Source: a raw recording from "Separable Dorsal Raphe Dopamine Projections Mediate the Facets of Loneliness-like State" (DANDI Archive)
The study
The authors ask how dopamine input from the dorsal raphe and 24 h of social isolation affect the way central amygdala neurons represent social and non-social stimuli. DAT-Cre mice express red-light-gated ChrimsonR, or tdTomato as control, in dorsal raphe dopamine neurons. Each mouse explores a three-chamber arena for 5 min, then for 10 min with an unfamiliar juvenile under one cup and a new object under another.

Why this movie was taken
It is one of many sessions compared across housing and light conditions. This is male C409 (ChrimsonR, intermediate rank), group-housed, red light off, freely moving. Amygdala neurons express GCaMP7f (brighter when active), imaged by one-photon miniature microscope through a GRIN lens. Left: spatially filtered fluorescence. Right: each pixel minus its 25th percentile in this clip. An outer ring is the lens rim, which can flicker with motion; dark halos round active cells come from the filter. The authors motion-corrected the movie. The clip lasts 59.7 s (200 frames, 0.3 s apart, each averaging 6 raw frames), starting 8.2 min into a 16 min recording, by protocol with juvenile and object present. Approach times and scale are not given. It was not chosen for its content and may be uneventful.

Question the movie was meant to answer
Which parts of the field, if any, change in brightness during this minute, when, and do they look like cell activity or motion?

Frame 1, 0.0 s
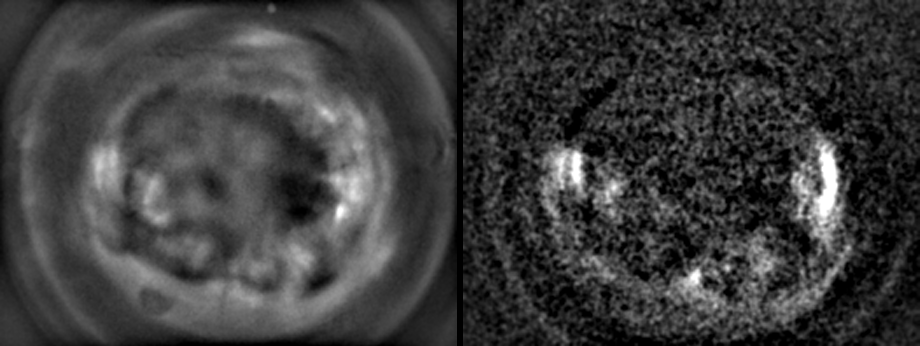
The central amygdala is a mostly GABAergic nucleus whose mutually inhibiting neurons weigh salient events, social ones included. Dopamine neurons of the dorsal raphe project to it and are reported to modulate affective behaviour (PMC9159529); here their axons carry ChrimsonR but the red light is off, so any release is the animal's own. When an amygdala neuron fires, calcium enters and GCaMP7f brightens within a fraction of a second, then fades over about a second or longer, so the experiment can ask which cells respond while this group-housed male explores with a juvenile and an object present.

At this moment the tissue near the lens margin stands above its own low baseline, while the centre stays near it. The strongest rise is a long, smooth arc on the lateral margin beside the darkest tissue, with paired streaks on the opposite margin and a compact spot near the lower margin. Arc shape alone does not exclude neurons, because GRIN lenses are strongly astigmatic and blur and merge peripheral cells (PMC12048154). A dark streak adjoining the paired streaks does suggest that the brain is displaced against the lens, so firing and displacement may both contribute; one frame cannot show a calcium rise and decay.

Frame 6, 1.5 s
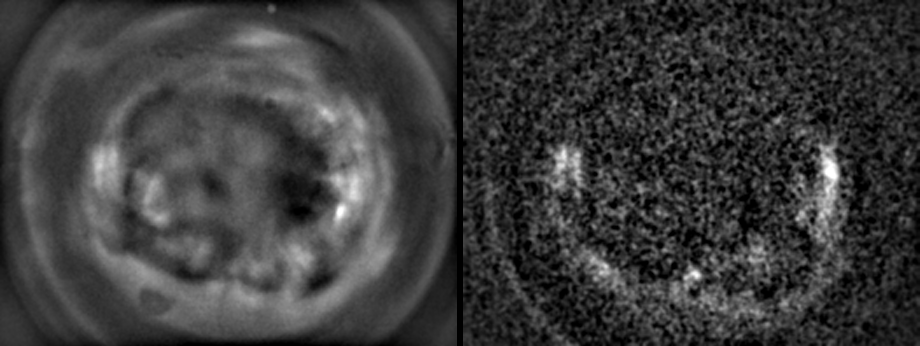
The tissue is relaxing toward its baseline, either because calcium is being cleared after activity that began before the clip or because the brain is settling back against the lens. The arc beside the darkest tissue and the paired streaks on the opposite margin weaken together and smoothly, each losing about a quarter to a third of its rise over the 1.5 s, and the arc shortens to its upper part. That pace is within reach of GCaMP7f, yet both sides fade in step and the dark streak above the paired streaks fills over the same time, as a shared mechanical relaxation would produce.

The blotch just inside the paired streaks fades faster, losing more than half of its rise by 0.9 s, which is compatible with GCaMP7f decaying after a burst that ended before or near the start of the clip. Its rise was not seen, so firing remains a guess. The compact spot near the lower margin is a weaker candidate: it dims at 0.3 s, smears at 0.6 s, nearly disappears and is compact again at 1.5 s. Such changes of shape within single frames are faster than calcium normally moves.

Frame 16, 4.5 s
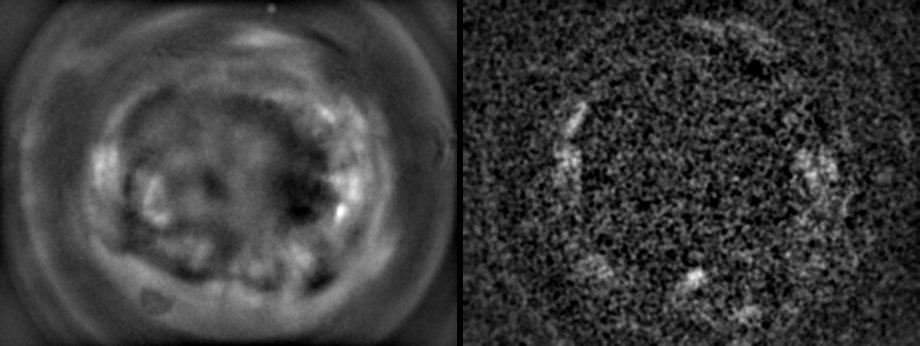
The tissue continues to settle, and no neuron shows a clear calcium transient. The arc beside the darkest tissue keeps fading and breaks up by about 3.0 s, while the paired streaks opposite weaken more slowly, so the two sides no longer fall strictly in step. By 4.5 s a new oblique streak lies above the paired streaks, where tissue was below baseline at the start, and a faint band appears on the upper rim. The reversal above the streaks fits a slow shift of the brain. The rim band lies beyond the resolved cells, so it is probably mechanical too, although blurred peripheral tissue could contribute.

Where the arc was, two small patches stand side by side at 3.6 s, blur at 3.9 s and return at 4.5 s. They could be neighbouring somata, but so fast a dip and return fits shifting edges better than GCaMP7f decay. The compact lower spot stays in place but flickers similarly, with a trailing edge; weak repeated firing remains possible. The centre stays near baseline, giving no sign of widespread activation.

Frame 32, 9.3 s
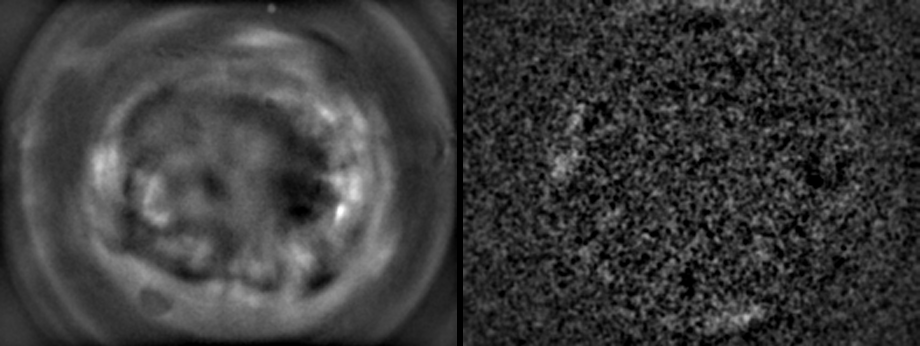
The compact lower-margin spot brightens and then drops out too fast for calcium alone, so it is a doubtful neuron. It stays in one place and is strongest from 5.1 to 5.7 s, but between 6.0 and 6.3 s it loses more than four-fifths of its brightness, and it is partly back by 6.6 s. GCaMP7f does not clear and return like that: clear cells in a no-opsin control mouse of this study lose at most about two-fifths of their range in 0.3 s. At the same step the tissue beside the darkest region falls to a sharp below-baseline hole and the paired streaks dim, so a brief brain shift is the likeliest cause. The slower fade from 6.9 to 7.8 s and a short return at 8.4 to 8.7 s could contain weak firing.

The tissue beside the darkest region still behaves like a moving edge: its patches give way to a more lateral band by 5.4 s, the hole persists to about 7.8 s, a patch brightens briefly at 8.4 s and darkness follows again at 9.3 s. Opposite, the signal only waxes and wanes, and the centre remains near baseline.

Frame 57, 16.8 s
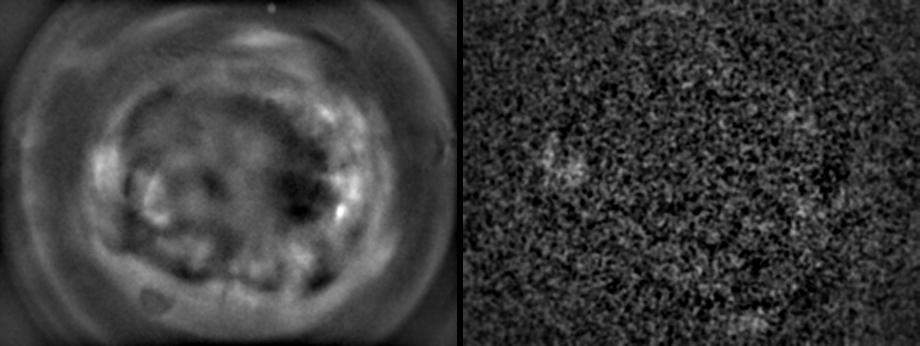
A thin strip of tissue on the upper rim brightens and fades at a pace that suits calcium, although brain displacement cannot be ruled out. The streak rises within about 0.6 s, holds from 11.1 to 11.4 s and then declines smoothly in place, falling to about half by 12.3 s, while the outer ring shows no strong arc. Because GRIN lenses blur cells near their edge (PMC12048154), a thin streak there could be one or more active cells or processes outside the sharp field. A patch beside the darkest tissue rises with it from 10.5 s and is lost soon after 11.7 s. Shared timing could mean joint firing, but that patch borders a steep edge, where a small shift would have the same effect.

The lower-margin spot may also have fired. Its site is dark at 13.5 s, then brightens through 14.1 s to a peak at 14.7 to 15.0 s, stays bright to 15.6 s and fades unevenly until 16.8 s while most of the field is quiet. This build-up and two-second fall suit a burst, but a dip at 15.9 s shows that its flicker continues. The centre stays near baseline.

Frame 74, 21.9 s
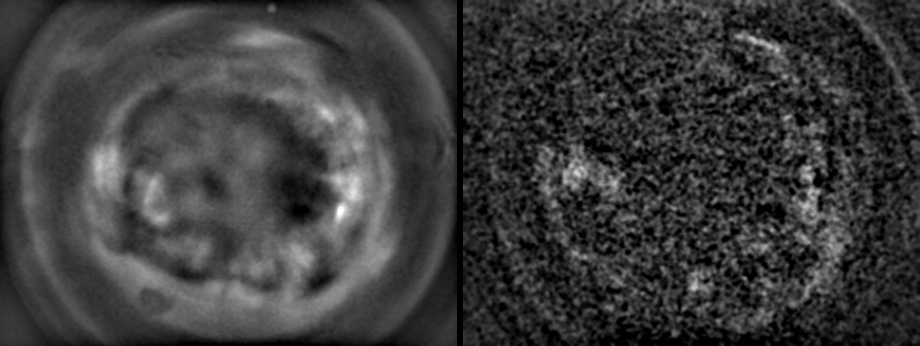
The brain makes its clearest displacement against the lens so far, and this dominates any neuronal activity. A faint band on the upper margin becomes a sharp streak by 20.1 s, together with an arc on the outer ring, where no neurons lie. At the same time the tissue beside the darkest region and the tissue by the paired streaks drop below baseline, and both brighten again by 21.9 s while the upper streak weakens. Opposite sides falling and recovering with the ring fit a shift and partial return better than two groups of neurons firing, although the upper streak's slow fade leaves some calcium signal possible there.

Before this, the tissue at the paired streaks rises within about 0.6 s to a peak at 17.1 to 17.7 s, then fades and narrows to a lateral strip by 18.6 s, while the upper rim is quiet; local firing is possible, though the changing shape is ambiguous. The lower spot becomes compact at 18.9 s, just before the displacement builds, and fades through 20.1 s. It is bright again at 21.3 to 21.6 s and dimmer at 21.9 s. Brief firing could explain the first rise, but displacement overlaps the second. The centre shows no widespread activation.

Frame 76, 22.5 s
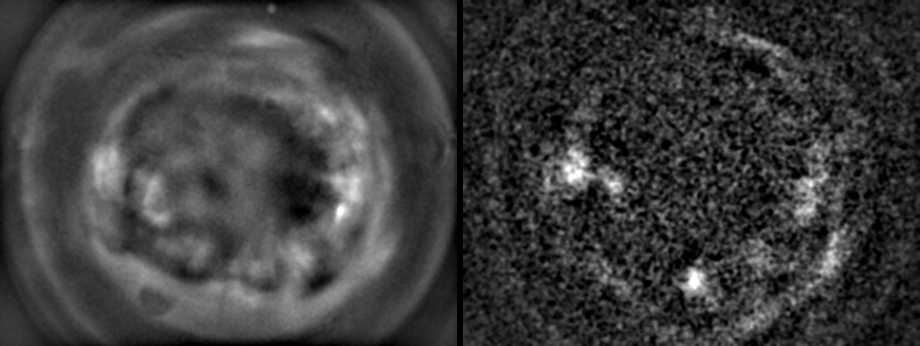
The brain swings back from its displacement, and tissue all round the margin brightens with it, so no single neuron can be credited with the rise. The outer-ring arc is gone by 22.2 s and the upper streak softens. By 22.5 s the lower spot, the tissue inside the paired streaks, the tissue beside the darkest region and a rim-following arc below it are all at or near their brightest of the last seconds. The lower spot had dimmed and stretched into an oblique streak at 22.2 s before becoming compact and about twice as bright at 22.5 s. A rise within 0.3 s suits GCaMP7f after a burst, but rising with the rest of the margin as the brain returns, it is weak evidence for firing.

Just inside the paired streaks, the blotch resolves into two adjoining patches that have built up over more than a second. They may be neighbouring somata, and their steady rise is more like calcium than the lower spot's jump, but a shared shift remains possible. The centre stays near baseline.

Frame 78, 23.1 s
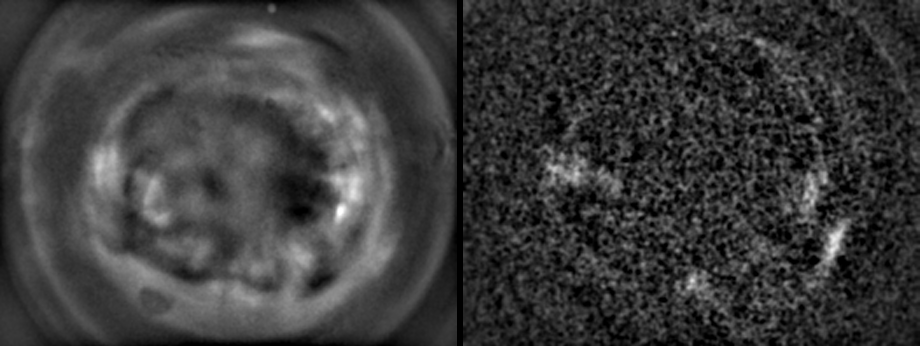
The whole margin is dimming together, as expected if the brain's return swing is over, though calcium clearance could contribute. The lower spot falls to about half by 23.1 s and loses its compact outline. GCaMP7f could fall that fast after a brief burst, but a pure calcium decay should dim a cell without changing its shape, so movement probably contributed.

The two patches inside the paired streaks smear together at 22.8 s and fade over the same 0.6 s. Their pace is also within reach of GCaMP7f, but fading in step with the lower spot and the tissue beside the darkest region favours a shared cause. An arc returns faintly on the outer ring at 22.8 s, where no neurons lie, while the rim arc below the darkest tissue tightens into a brighter streak; both changes suggest that the brain is still moving against the lens. The centre stays near baseline.

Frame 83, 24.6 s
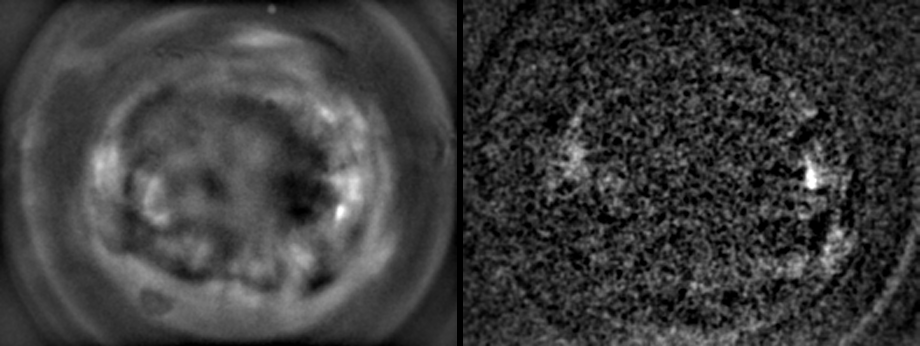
The brain is shifting against the lens again, and a neuron beside the darkest tissue may be firing within that movement. After a lull from 23.4 to 24.0 s, a diffuse patch there condenses into a compact bright spot at 24.3 s and sharpens at 24.6 s. That rise suits GCaMP7f after a burst. However, the spot sits at the steepest boundary between bright and dark tissue, where a small shift would also brighten it, and below-baseline tissue opens beside it. Meanwhile the rim arc below it loses its sharp edge and spreads, the streaks on the opposite margin strengthen and become more upright, and an arc is clear on the outer ring by 24.6 s. These joint changes favour motion; a slow fade in place would support firing.

The lower-margin candidate loses the rest of its signal between 23.1 and 23.4 s, too abruptly for GCaMP7f clearing by itself, and then shows only faint, changing traces with no new build-up, so it gives no evidence of firing. The centre stays near baseline.

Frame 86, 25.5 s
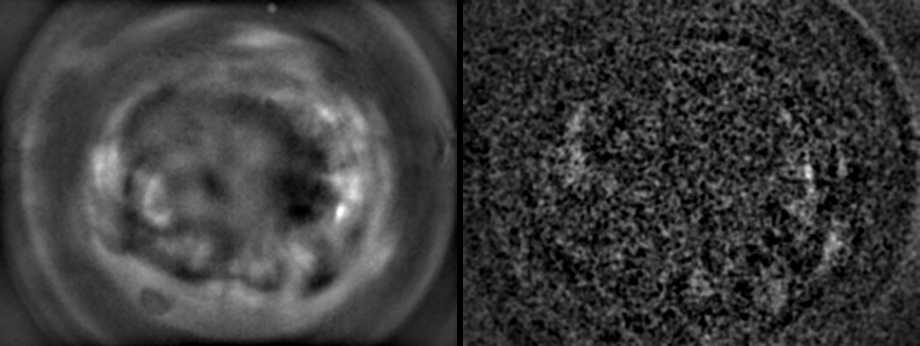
The bright spot beside the darkest tissue now looks more like a shifting boundary than a neuron that fired. It holds its place, slightly narrower, at 24.9 s, but by 25.2 s it has given way to a weak horizontal streak, and at 25.5 s to a thin upright one. GCaMP7f decay should dim a cell within a constant outline, so the change of shape points to movement, although a burst could be hidden beneath it. The arc on the outer ring also fades from its lower part and reappears on its upper part by 25.5 s, which suggests that the brain's displacement against the lens is changing direction.

The lower-margin candidate stays at a low level. A small compact spot is visible at 24.9 and 25.2 s, then spreads at 25.5 s as a second diffuse patch appears nearby, but its overall brightness hardly rises, so a burst there is no more than possible. The centre stays near baseline.

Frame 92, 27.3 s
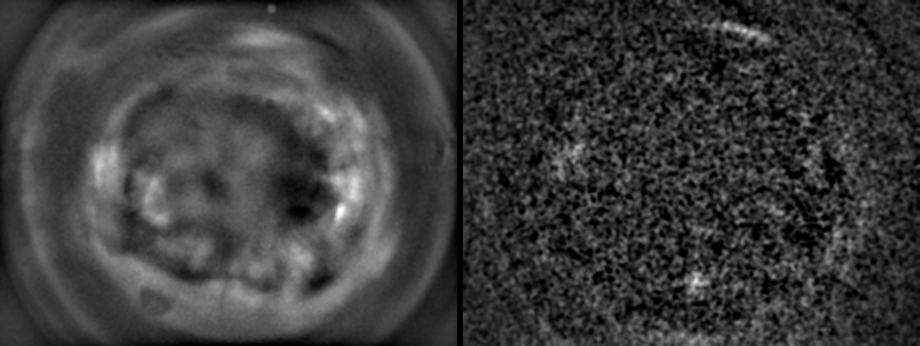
The lower-margin neuron, or tight group, may have fired again, with a time course that suits calcium. Only a thin trace remains there at 25.8 s. It builds through 26.1 s into a compact, rounded spot by 26.4 s, peaks at 26.7 s, then dims at 27.0 and 27.3 s in nearly the same place. A rise over about 0.6 to 0.9 s and a fading that largely keeps the spot's outline fit calcium entering during a burst and then being cleared, as in the bout near 15 s. The same spot's earlier one-frame dropouts mean that a burst cannot be taken as certain.

The brain is also moving. Beside the darkest tissue, the thin upright streak broadens, narrows and is replaced by a below-baseline hole by 26.7 s, while faint bands on the upper rim give way to a sharp streak at 27.3 s. That rim streak strengthens as the spot dims, so the two follow different time courses, although motion may still distort the spot's size. The centre stays near baseline.

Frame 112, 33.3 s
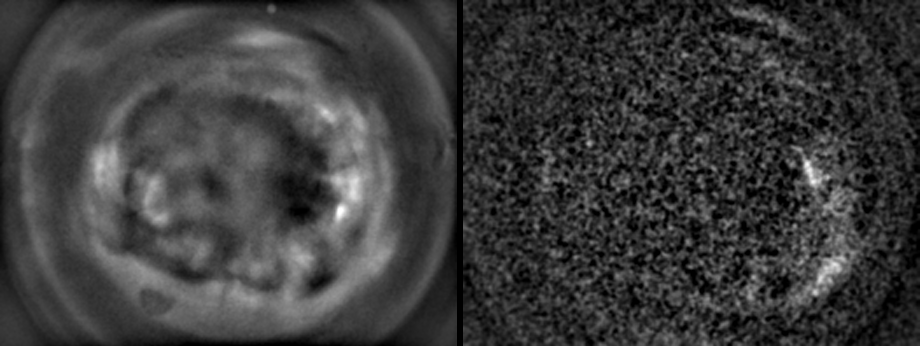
The lower-margin candidate loses its signal, but unevenly, which leaves firing only possible. It is still nearly as bright at 28.2 s as at 27.3 s, fades through 28.8 s, is absent at 29.1 s, flickers back at 29.4 s and is lost by 29.7 s. The slow part of this fall suits GCaMP7f clearing; the disappearance and return do not. The site then lies below baseline, intermittently, from 30.3 to 32.1 s, through quiescence, a small local shift, or both.

Beside the darkest tissue, a compact bright patch appears at 28.5 to 28.8 s with a dark hole directly below it, then gives way to weaker, changing patches until about 31.8 s and is gone in the lull at 32.4 s. A bright patch joined to a dark one is typical of a displaced edge, although a weakly active cell could be hidden there. By 33.3 s a sharp oblique streak stands there, together with a long arc along the rim below and faint upper-rim bands, which points to a new brain displacement. The centre stays near baseline.

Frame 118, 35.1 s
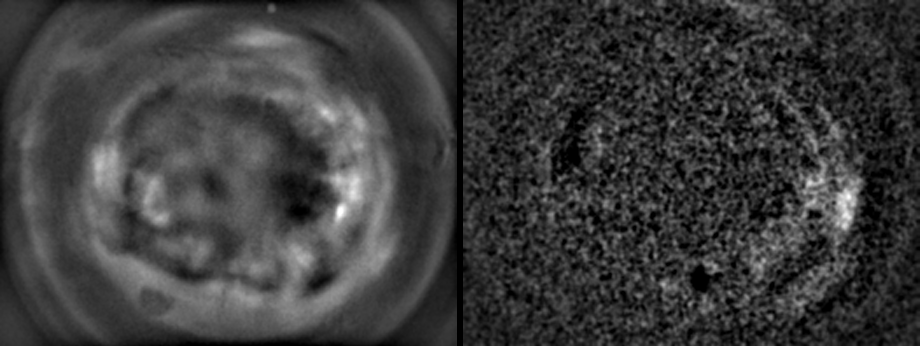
The lateral margin brightens broadly, which fits a brain shift better than one neuron's burst. The oblique streak beside the darkest tissue loses half its brightness within 0.3 s, and a broad band replaces it along the lateral margin by 33.9 s while the rim arc below peaks at 33.6 to 33.9 s and then fades over about a second. The band narrows to an elongated patch that is brightest at 35.1 s. That pace would also allow neuropil calcium, but the tissue by the paired streaks opposite falls below baseline from 34.5 s, leaving a dark crescent, and opposite changes on the two sides favour displacement.

The lower-margin spot is a compact dark hole at 34.2 s, faintly bright at 34.5 to 34.8 s and dark again at 35.1 s. A fall from above to below baseline in 0.3 s is too quick for GCaMP7f, and most of the field changes no more than usual at that step, so something local, such as slight focal movement, seems to switch this spot. That weakens its earlier rises as evidence of bursts. The centre stays near baseline.

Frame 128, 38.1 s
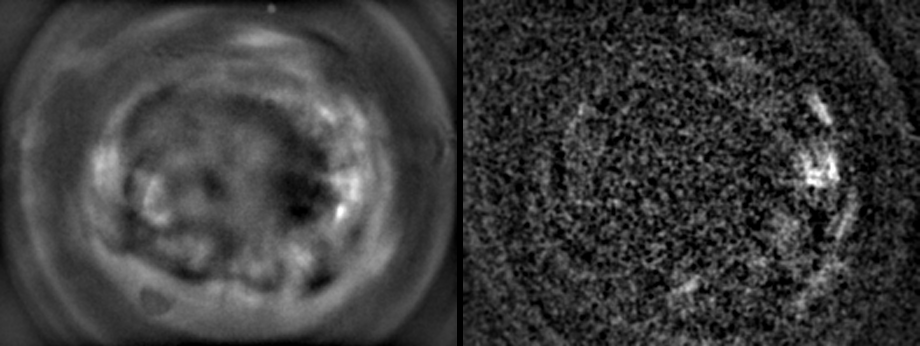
A neuron, or tight group, at the upper-lateral edge of the tissue has probably fired, the clearest calcium-like event so far. An elongated patch, absent at 35.4 s, rises almost fully between 35.7 and 36.0 s, peaks at 36.3 s and then fades smoothly in place, reaching half its peak by 38.1 s. A fast rise and slow decay are the signature of GCaMP7f after a burst, and the change is almost purely a brightening, without the matching dark patch that a moved edge leaves. Its stretched outline along the rim may be an off-axis cell blurred by the GRIN lens. The brain does shift as it begins, with paired bright and dark bands on the upper rim, but the outer ring is back by 36.9 s while the patch keeps fading slowly, so displacement alone is a poor explanation.

By 38.1 s the brain has probably shifted again. Beside the darkest tissue, a thin arc breaks into weak patches, then a compact bright cluster forms above newly below-baseline tissue. Opposite, the dark crescent gives way to a faint bright edge, and an arc reaches the outer ring. The cluster could hide firing, but its decay is unseen.

The dark hole at the lower-margin site is gone by 35.7 s; a compact spot at 37.8 s is already an oblique streak at 38.1 s. The centre stays near baseline.

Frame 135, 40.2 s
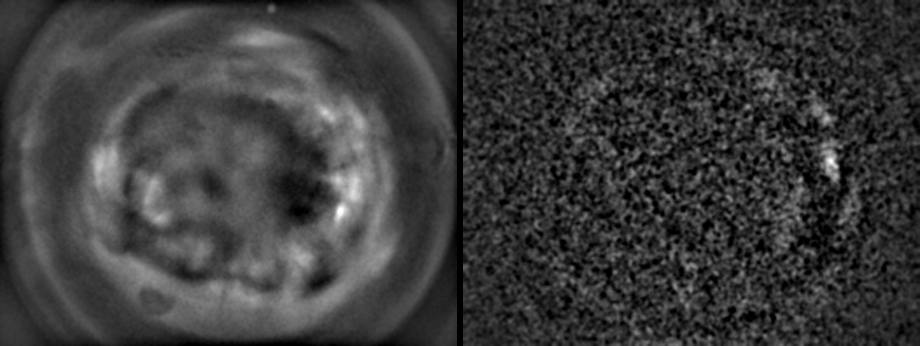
The upper-lateral neuron completes its probable calcium decay, and one or two cells beside the darkest tissue may have fired. The upper-lateral patch keeps dimming smoothly and in place, down to a faint remnant by 40.2 s, with no change of pace as other tissue shifts. Such an uninterrupted fall over several seconds fits GCaMP7f clearing and strengthens the case for a real burst there.

Beside the darkest tissue, the cluster resolves into two adjoining patches by 38.4 s, which keep their places through 39.0 s. The inner patch weakens slightly by 39.6 s and is lost by 40.2 s, mostly in 0.3 s, faster than a calcium decay should be. The outer one peaks at 38.7 s, falls to about half in 1.5 s and remains small at 40.2 s, which suits GCaMP7f better. Still, both straddle a steep edge, and below-baseline tissue opens below them as they fade, so a slow brain shift could do the same.

The lower-margin candidate may have fired briefly: it is compact and bright at 39.0 s, stays fairly bright to 39.6 s and is gone by 40.2 s. However, rim arcs on opposite sides and a faint outer-ring arc accompany its appearance, so motion contributes. The centre stays near baseline.

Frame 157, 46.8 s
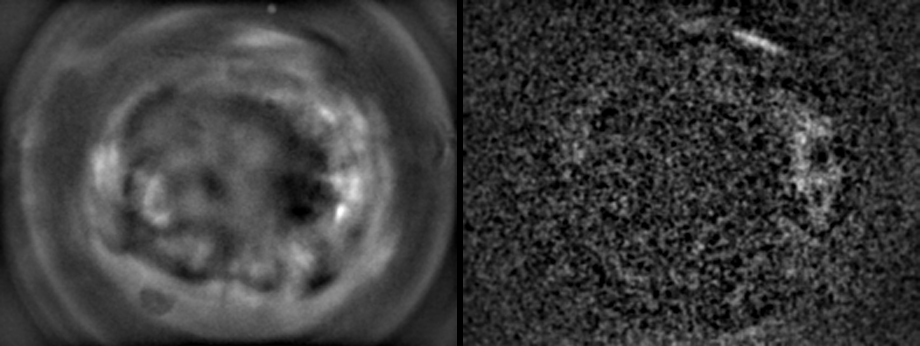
A neuron on the margin opposite the darkest tissue may have fired. Above the paired streaks, a faint trace at 42.3 s becomes a small elongated patch by 43.5 s, is strongest around 44.1 to 44.7 s and weakens in place by 45.6 s, brightening with little matching darkness. Repeated firing could sustain such a build-up before GCaMP7f decays, although a slow shift is possible. The upper-rim streak also brightens at 42.6 to 44.1 s and again within about 0.6 s at 46.2 s. The second rise comes without an arc on the outer ring, so blurred peripheral cells there are as possible as displacement.

Beside the darkest tissue, the inner patch returns at 41.4 to 41.7 s, joined to the outer one, while tissue opposite falls slightly below baseline. A second burst is possible, but the opposing changes make my earlier case for firing there less secure. From 42.3 s mostly a narrow lateral patch remains; a compact spot at 46.2 s becomes a broad, hollow patch by 46.8 s, a change of shape that points to motion.

The lower-margin candidate shows no clear burst: a faint spot at 40.8 s gives way to a dark hole at 41.4 s, and its site stays low to 46.8 s. The centre stays near baseline.

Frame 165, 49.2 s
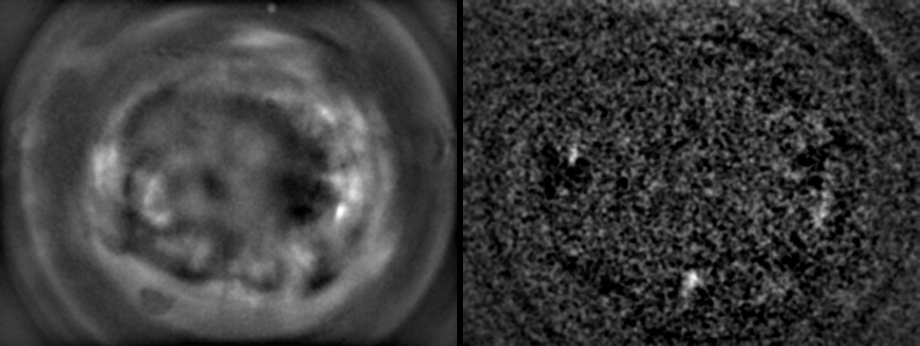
The lower-margin neuron, or tight group, may have fired a sustained series of spikes. Its spot is faint at 46.8 s, compact and bright by 47.1 s, and stays in place for the next two seconds, strongest around 48.3 to 48.9 s and slightly weaker at 49.2 s. Meanwhile the upper-rim streak fades almost completely by 48.9 s and an outer-ring arc comes and goes, so the spot does not follow the displacement. Repeated firing would keep GCaMP7f bright this long, and this is its steadiest bout, but a changing tail and the spot's earlier one-frame dropouts leave a local shift possible.

Beside the darkest tissue, the hollow patch condenses at its lower end into a bright spot at 47.1 to 48.0 s, narrows to a streak and fades by 49.2 s. Its decline over about two seconds suits a cell that fired there, but the adjoining hole and changing shape leave motion likely. Near the paired streaks, a bright speck beside a new dark hole at 49.2 s suggests another shift. The centre stays near baseline.

